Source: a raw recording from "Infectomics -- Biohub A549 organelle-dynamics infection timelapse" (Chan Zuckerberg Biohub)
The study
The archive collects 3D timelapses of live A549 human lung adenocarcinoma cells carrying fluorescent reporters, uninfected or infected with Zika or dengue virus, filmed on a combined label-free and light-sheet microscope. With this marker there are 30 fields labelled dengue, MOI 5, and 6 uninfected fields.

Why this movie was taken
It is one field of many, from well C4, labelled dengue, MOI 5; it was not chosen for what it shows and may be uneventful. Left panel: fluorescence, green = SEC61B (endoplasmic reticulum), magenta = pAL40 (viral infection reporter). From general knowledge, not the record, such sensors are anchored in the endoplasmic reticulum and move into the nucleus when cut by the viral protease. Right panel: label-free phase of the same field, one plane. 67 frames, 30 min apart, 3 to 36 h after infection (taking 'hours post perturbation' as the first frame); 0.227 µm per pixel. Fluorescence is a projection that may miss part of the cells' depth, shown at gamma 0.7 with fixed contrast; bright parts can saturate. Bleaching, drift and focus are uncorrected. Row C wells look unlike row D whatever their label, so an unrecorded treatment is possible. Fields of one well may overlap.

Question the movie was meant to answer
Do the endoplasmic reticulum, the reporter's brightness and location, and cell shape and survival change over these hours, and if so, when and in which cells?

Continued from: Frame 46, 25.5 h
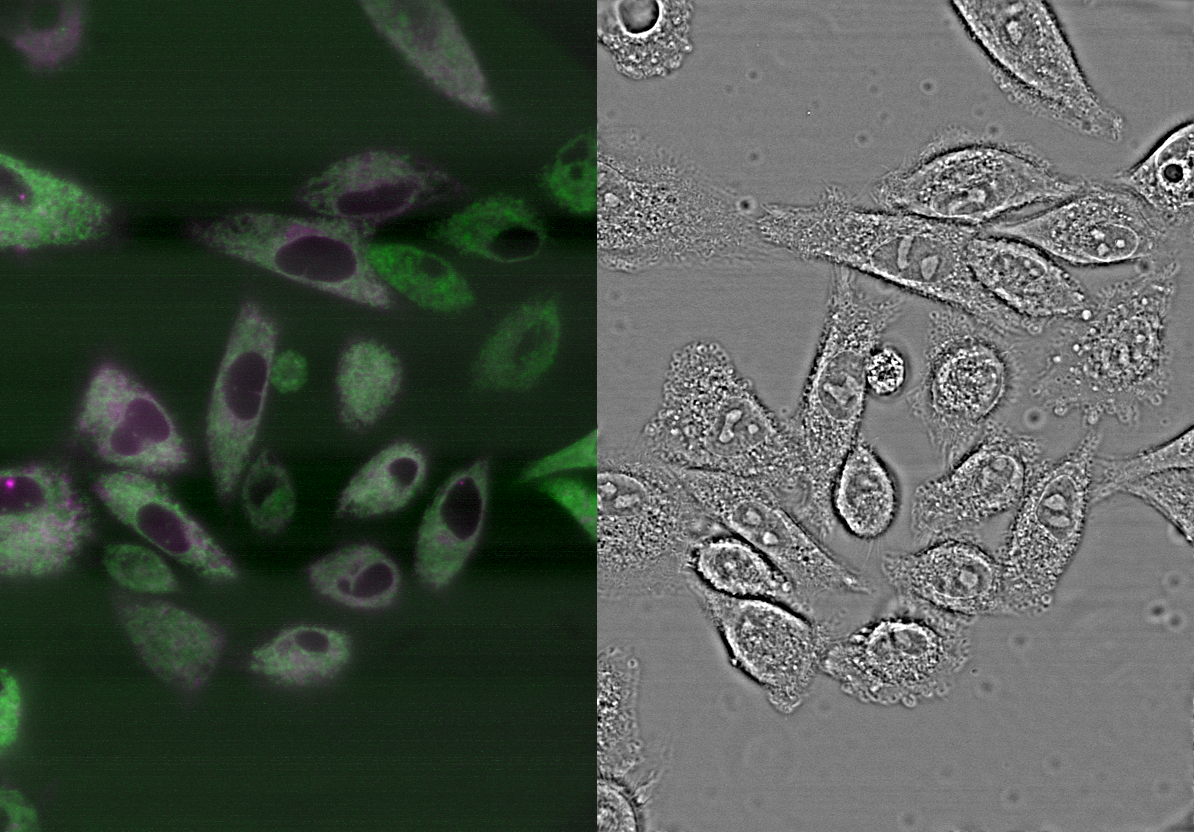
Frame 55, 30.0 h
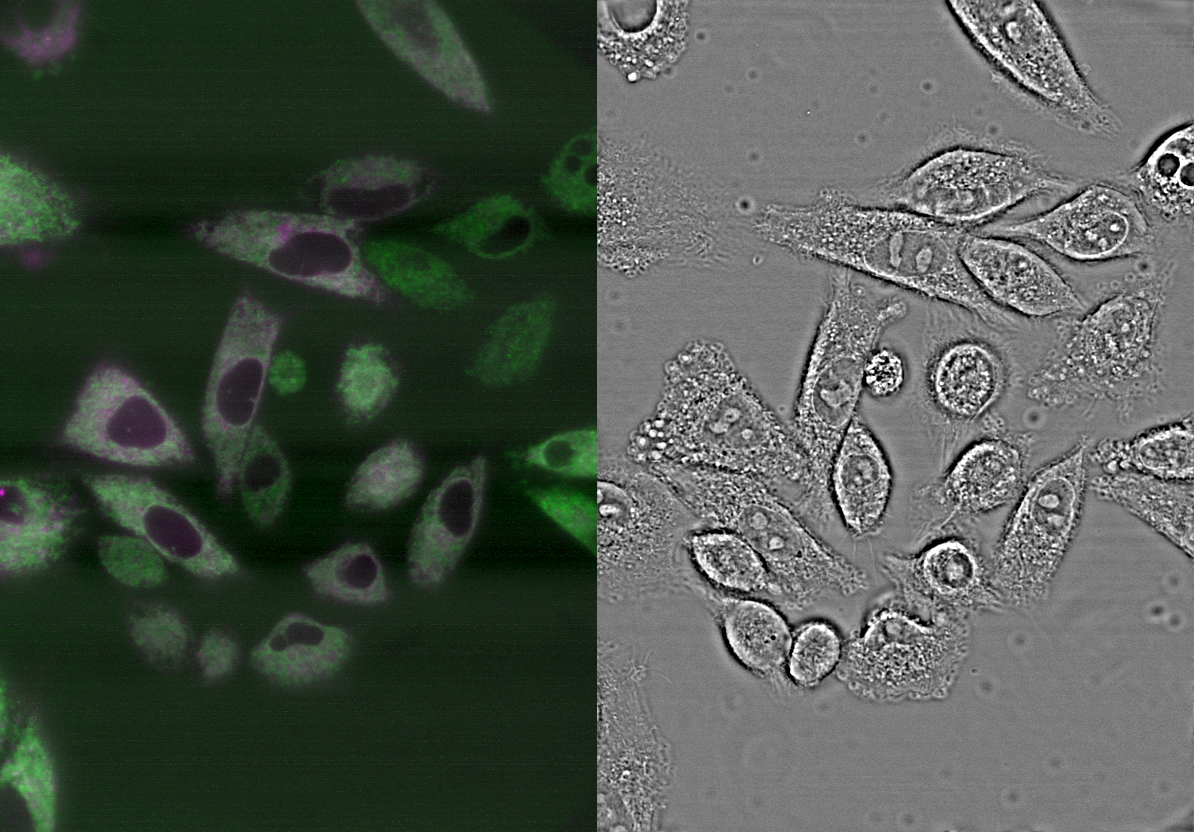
The cell cycle is still running at 25.5 to 30 h. The lower-left cell of the group was spread at 27.0 h and a sphere with diffuse, dispersed ER by 28.0 h; by 29.5 h it was two touching bodies of similar size, so this was probably an equal division, although neither nucleus is yet resolved and one body has since begun to look larger, probably by spreading. At the right edge, a strongly SEC61B-positive cell rounded at 27.0 to 27.5 h, blebbed at 28.5 h and was spread with an ER-lined nucleus by 30.0 h, probably another division with the sister out of view. The rounded cell at the lower-left edge had flattened by 26.0 h.

Meanwhile several central cells keep contracting. The small cell beside the lowest spread cell has lost almost half of its footprint since 25.5 h, while its neighbours right of centre stay drawn in and their nuclei become veiled by ER.

In the reporter-rich cell left of centre the nuclear notch was still present at 26.5 h and gone by 28.5 h, so that folding was reversible. Round bodies, blebs or vacuoles, now crowd its outer edge. The lowest spread cell instead gained a lobed nucleus from 27.0 h.

The upper elongated cell has built up a juxtanuclear reporter patch, probably in its Golgi, but its nuclear signal only keeps pace with the cell. No readable nucleus clearly gains diffuse reporter; protease activity remains undetected.

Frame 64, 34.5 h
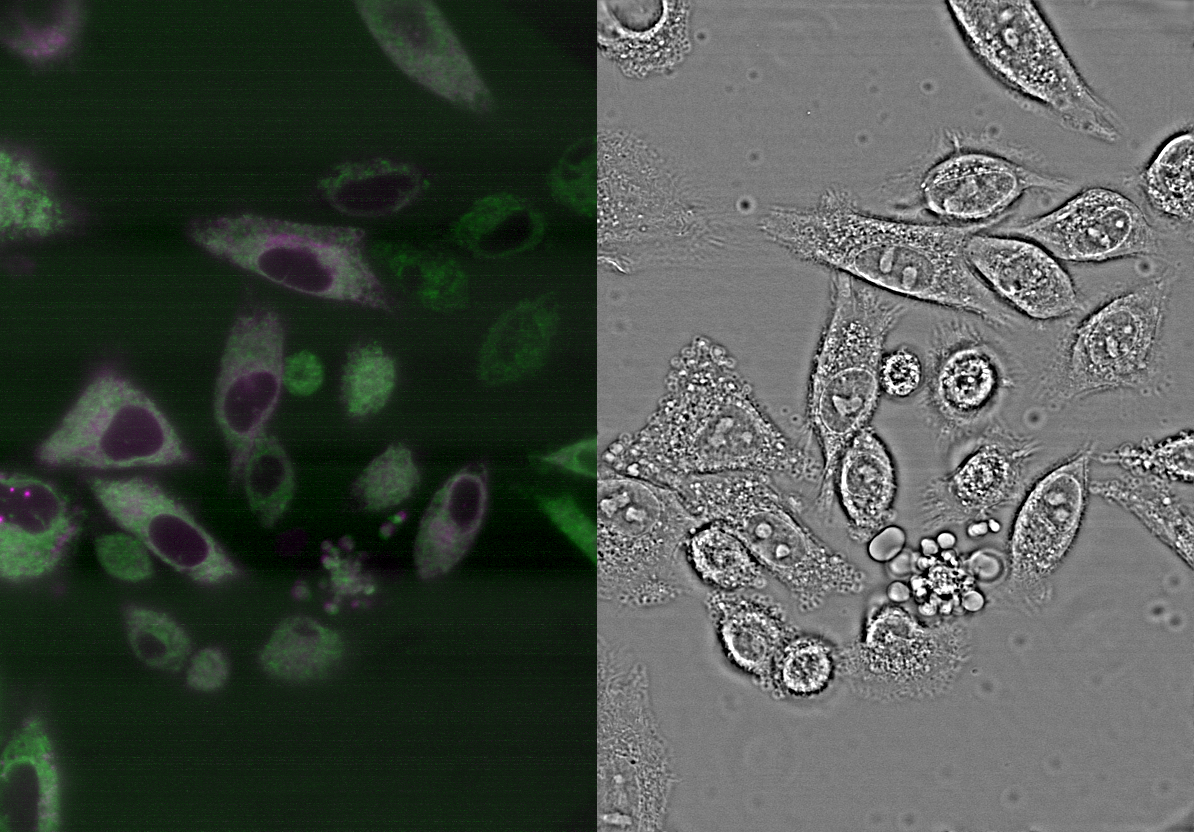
One cell has died, the first clear death of a full-sized cell here, in a pattern that fits apoptosis. The small cell with fine processes beside the lowest spread cell, the slow-spreading daughter of the 7 h division, had been contracting for hours and had shrunk to roughly 100 µm², about half its area at 25.5 h. It still held a shrunken, ER-lined nucleus at 33.0 h, and by 33.5 h it had broken into a cluster of round bodies. Some bodies are rich in ER and others in reporter, so packaging was uneven; by 34.5 h several have moved apart, and some look swollen and pale, perhaps losing membrane integrity. Its nucleus showed no clear reporter gain beforehand, so a viral cause is unproven; stress or treatment remain possible. The cell above the upper elongated one has also drawn in its margins since about 31 h.

The larger body of the pair born near 29.5 h now has a SEC61B-rimmed nucleus and is spreading, confirming division, while its smaller sister stays round. The reporter-rich cell left of centre lost its edge bodies and broadened, so they were transient. The far-left nucleus now shows two or three reporter spots, more consistent with aggregates than with a diffuse protease-released pool. Other readable nuclei show no sustained gain.

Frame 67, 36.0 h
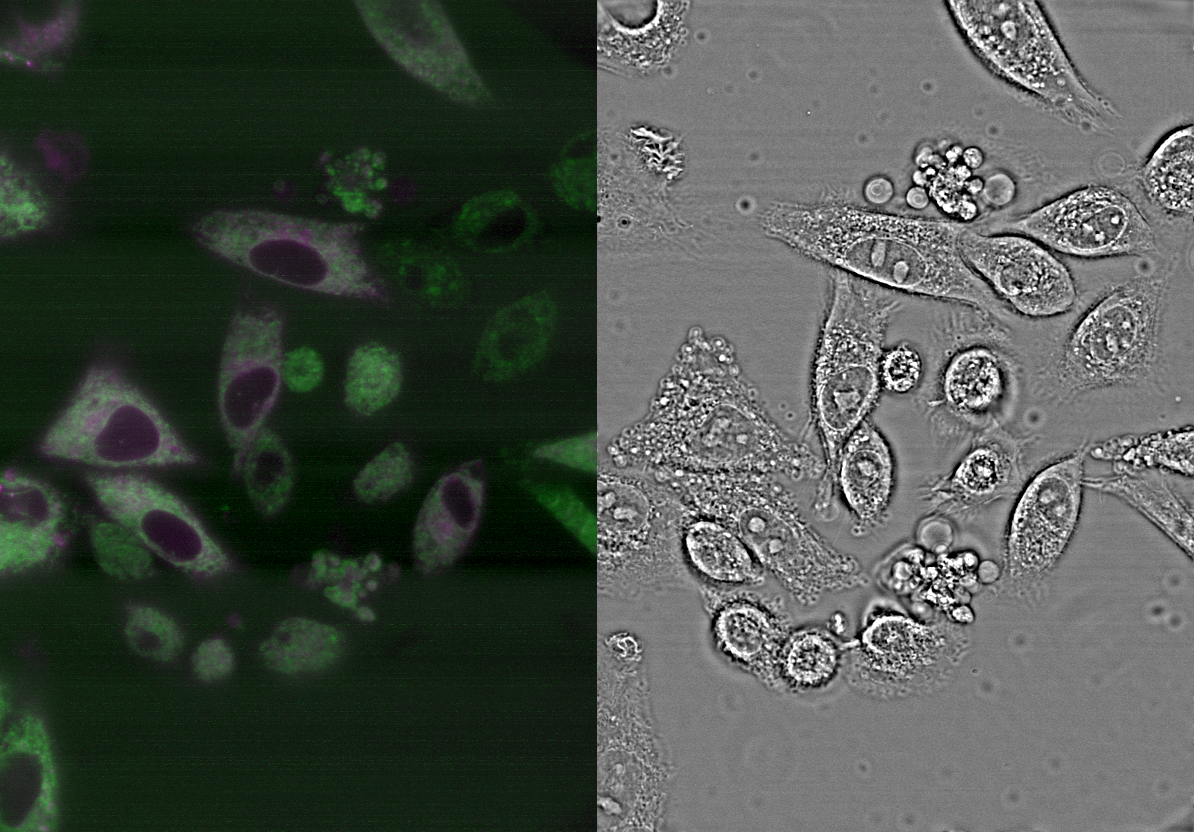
A second cell has died within about two hours of the first, again in a pattern that fits apoptosis. The cell above the reporter-rich elongated one, a daughter of the first division at 4 h, was still attached at 34.5 h, with its margins drawn in and thin ER around a nucleus holding only faint reporter. By 35.0 h it had rounded and blebbed, and by 35.5 h it had burst into widely scattered bodies. At 36.0 h a compact, ER-rich cluster remains with two pale, swollen bodies carrying mostly reporter; the other bodies have probably floated off or been pulled back. Contraction preceded both deaths, but neither nucleus gained reporter, and a cell in an uninfected field of this row fragmented in the same way at about 30.5 h. Stress or a treatment could therefore explain them without virus, though infection is not excluded.

The far-left nucleus still carried a bright spot at 35.5 h and shows none at 36.0 h, only an ER-lined fold; a loss within 30 minutes fits movement out of view. Other survivors keep a connected ER and stable nuclear reporter, unlike a dengue field of another row in which reporter fills most nuclei by about 15 h. Through 36 h these cells divided, vacuolated, contracted and finally began dying, without detectable protease activity.

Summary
These A549 cells maintain a continuous ER while rebuilding it at each mitosis. From 3 to 20 h they divided repeatedly (about 4, 4.5, 7.5, 10, 11.5, 16.5 and 20 h), with a later division at 29.5 h and probable mitotic roundings at the field edges near 25.5 and 27–28.5 h. Each time, the ER folded into sheets or drew inward, nuclear reporter dispersed where readable, and daughters regained SEC61B-lined nuclei, often lobed at first and smoothing over hours. Most early daughters spread within about an hour; those born at 20 h stayed compact. Large vacuoles displaced ER in several cells, coming and going without preventing division. Reporter began in bright juxtanuclear clusters and puncta, plus a diffuse nuclear pool that differed between cells; most clusters had faded by 21 h. From about 22 h several central cells contracted slowly, and two cells fragmented in an apoptosis-like way (33–33.5 h and 34.5–35.5 h), both after contracting. In other work dengue copies itself in remodelled ER and cuts such reporters; here neither step was demonstrated.

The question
The movie answers it partly. Cell shape and survival clearly change: divisions are frequent to 20 h, then sparse, followed by contraction and two deaths (compare 21.0 and 36.0 h). The ER reorganises at mitosis, around vacuoles and in dying cells; surviving spread cells show no obvious dengue-like remodelling at this resolution. Reporter and ER signals both fall by about 70% over the movie, and two uninfected fields of this row fade by a similar 60–70%, so the dimming is probably mostly bleaching and not infection. The reporter's location does not shift: only 2–12% of readable nuclei outshine their surrounding ER in any period, as in one uninfected field of this row (0–9%; a second, with few cells, reaches 28%). In a dengue field of row D about 70% do so from 11–15 h onward, and in U2OS cells with a similar ER-anchored sensor translocation began near 8 h after infection [PMC9640912]. Strong protease activity would therefore probably have been seen. Whether these cells were not infected, or an unrecorded treatment kept the protease low, cannot be told; veiled nuclei and fading could still hide weak cleavage. Uninfected fields of this row also show compact daughters and a similar death, so neither can be assigned to dengue.

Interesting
1. Reporter clusters largely fade by 21 h, but they lose contrast over their cells in uninfected fields too, so the loss is not a dengue effect. Against it, the upper elongated cell rebuilds a juxtanuclear patch between about 18 and 30 h without a lasting relative gain in its nucleus. Reporter synthesis or Golgi trafficking may recover in single cells. Confidence is high in the shared fading, low in its cause; Golgi and lysosome markers and reduced illumination would test it.

2. Daughters born at 20 h remain small at 36 h, and older cells contract late; one loses nearly half its footprint between 18 and 36 h, and the first cell to die falls from about 270 to 100 µm² between 21 and 33 h. Pairs in uninfected fields of this row, born near 17 and 23 h, also stay compact. Weakened adhesion from light, culture stress or a treatment is more likely than virus. I am fairly sure of the contraction but not of its cause; compare spreading time between rows and light doses, with adhesion staining and viral antigen.

3. Vacuoles displace ER, disappear within about an hour, and at 11.5–12 h pass mainly to one daughter. They are probably macropinosomes or swollen endosomes, and unequal inheritance may be chance. Confidence is high for reversibility, low for identity; fluid-phase dextran, endosome markers and PIKfyve or macropinocytosis inhibitors could identify them.

